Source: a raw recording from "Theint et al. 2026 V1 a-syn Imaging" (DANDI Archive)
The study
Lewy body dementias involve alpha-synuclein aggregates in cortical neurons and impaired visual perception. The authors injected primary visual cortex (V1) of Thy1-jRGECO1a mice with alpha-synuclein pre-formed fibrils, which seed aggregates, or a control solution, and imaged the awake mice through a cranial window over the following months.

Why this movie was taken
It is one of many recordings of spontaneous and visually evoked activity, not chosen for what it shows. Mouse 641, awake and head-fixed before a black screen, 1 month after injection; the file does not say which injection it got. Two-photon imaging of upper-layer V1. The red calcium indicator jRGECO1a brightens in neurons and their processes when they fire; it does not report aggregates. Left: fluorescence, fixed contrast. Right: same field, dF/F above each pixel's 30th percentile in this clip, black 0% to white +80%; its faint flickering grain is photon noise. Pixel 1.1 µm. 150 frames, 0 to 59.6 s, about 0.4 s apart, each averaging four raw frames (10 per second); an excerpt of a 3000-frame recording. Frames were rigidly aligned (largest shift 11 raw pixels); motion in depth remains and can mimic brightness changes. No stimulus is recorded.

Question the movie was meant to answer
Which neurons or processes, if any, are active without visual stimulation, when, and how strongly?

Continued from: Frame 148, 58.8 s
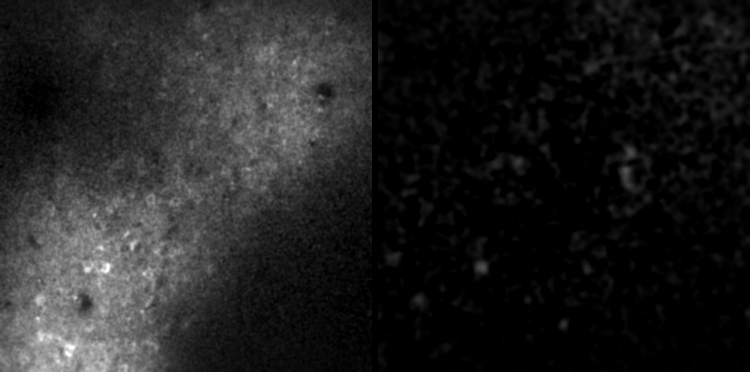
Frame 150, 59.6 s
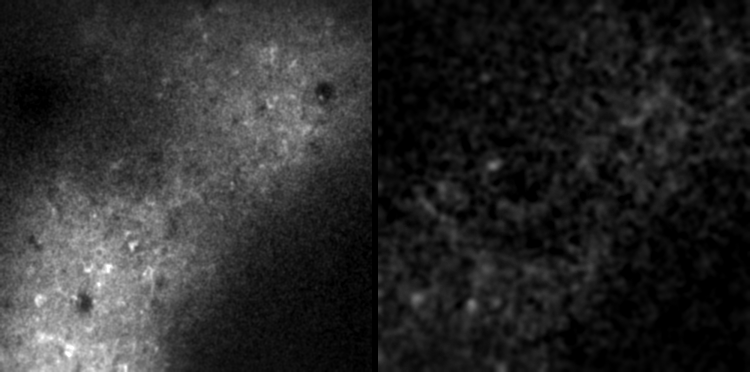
V1 ends the clip as sparsely active as it has mostly been, with a weak, diffuse neuropil lift and no neuron near the ceiling. The lift is clearest in the upper tissue at 59.2 s, about +7%, and covers the lower tissue equally by 59.6 s. Light pooled input to dendrites and axons could cause it, but a rise this small lies within the field's usual flicker, and the waist ring fades as cells sharpen near the upper vessel, so a small depth shift may contribute.

The one raised member of the ring-like pair grows slightly, to about +27% at 59.2 s, and is barely lower at 59.6 s, when the surrounding neuropil has come up toward it. Its partner never clearly rises. Weak independent firing is possible, but no decay has been seen by the end. The far-side spot at 59.2 s, about +40%, is the neuron that fired at 40.8 and 51.6 s, so a small further transient is plausible; two spots beside the lower vessel at 59.6 s are too close to the end to interpret.

Over the minute, brief single-cell bursts remain the best-supported activity, while shared activation is plausible but never cleanly separated from motion.

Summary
In upper-layer V1, spiking opens voltage-gated calcium channels, and jRGECO1a reports the calcium in somata and neuropil until it is cleared. Recurrent, thalamic and arousal-related inputs can sustain such firing without visual input, as known from other work. Here the network was mostly sparse: isolated neurons brightened in turn while most visible cells stayed near baseline. Clear candidate bursts came at 0.4, 7.6, 12.0-12.4, 13.6-14.0, 15.2, 17.6, 24.4, 31.6-33.6, 37.6-38.0, 40.4-40.8, 44.4, 47.6 and 55.2 s. Several cells fired more than once.

The main departure was a broad rise in neuropil and scattered somata, building from 18.4 s, widespread at 19.2 s, halved at 20.0 s, peaking at 20.8 s at about +34% in the lower tissue and +25% in the upper, and over by 22.4 s. A second, of about 20%, came at 27.6 s; others, near 10-15%, at 1.6, 26.4 and 30.0 s. Rises under 10%, as at 47.2, 51.2 and 59.6 s, are no larger than the field-wide fluctuations in comparison mice. Landmarks changed most at 18.4-21.6 and 27.6 s, so motion accounts for part of the two largest rises, perhaps most of that at 27.6 s.

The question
The movie answers this partly. Some neurons are very probably active without a recorded stimulus, sparsely and typically for about 0.8 s. The best evidence is cells that rise and decay in place among steady landmarks: the near-waist neuron at 7.6, 15.2 and 26.0 s, the waist soma at 13.6 s (about +130%), the ring near the upper vessel at 24.4 s, the far-side neuron at 40.8 s and one of the ring-like pair at 47.6 s. Several pass the +80% ceiling, the strongest by about +150% within the broad rise. Neuropil rises are weaker. Those limited to one region, around the upper vessel at 24.8 s (+11%) and in the lower tissue at 55.2 s (+18%), are the most plausible local population activity because a field-wide brightness change would not spare the rest; the rise at 19.2-21.2 s is larger but mixed with motion. Its fast falls are not evidence of motion, because the indicator halves in about 0.11-0.18 s in Thy1 lines [PMC6181368]. Single spikes, the dark flanks and any effect of alpha-synuclein cannot be judged.

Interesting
First, one round soma beside the lower vessel looks uniformly filled at 22.0 s, but it is a faint disc at rest, fills again at 55.2 s and fades within about a second both times. It is therefore probably a repeatedly bursting neuron, not one with indicator trapped in its nucleus, which was not seen in these lines [PMC6181368]; confidence is moderate. Depth stacks would test it.

Second, neighbours diverge: the upper-edge cell fires again at 32.8 and 33.6 s while its partner declines, and one of the ring-like pair fires at 47.6 s without the other. This could reflect distinct inputs; confidence is moderate. Faster volumetric imaging with a calcium-independent reference would test it.

Third, neuropil keeps rising to 20.8 s while many bright somata change. Incoming axons and dendrites may share a drive that few local somata follow; confidence is low, because depth shifted in the same frames. Pupil and running records with axon-targeted imaging would help.

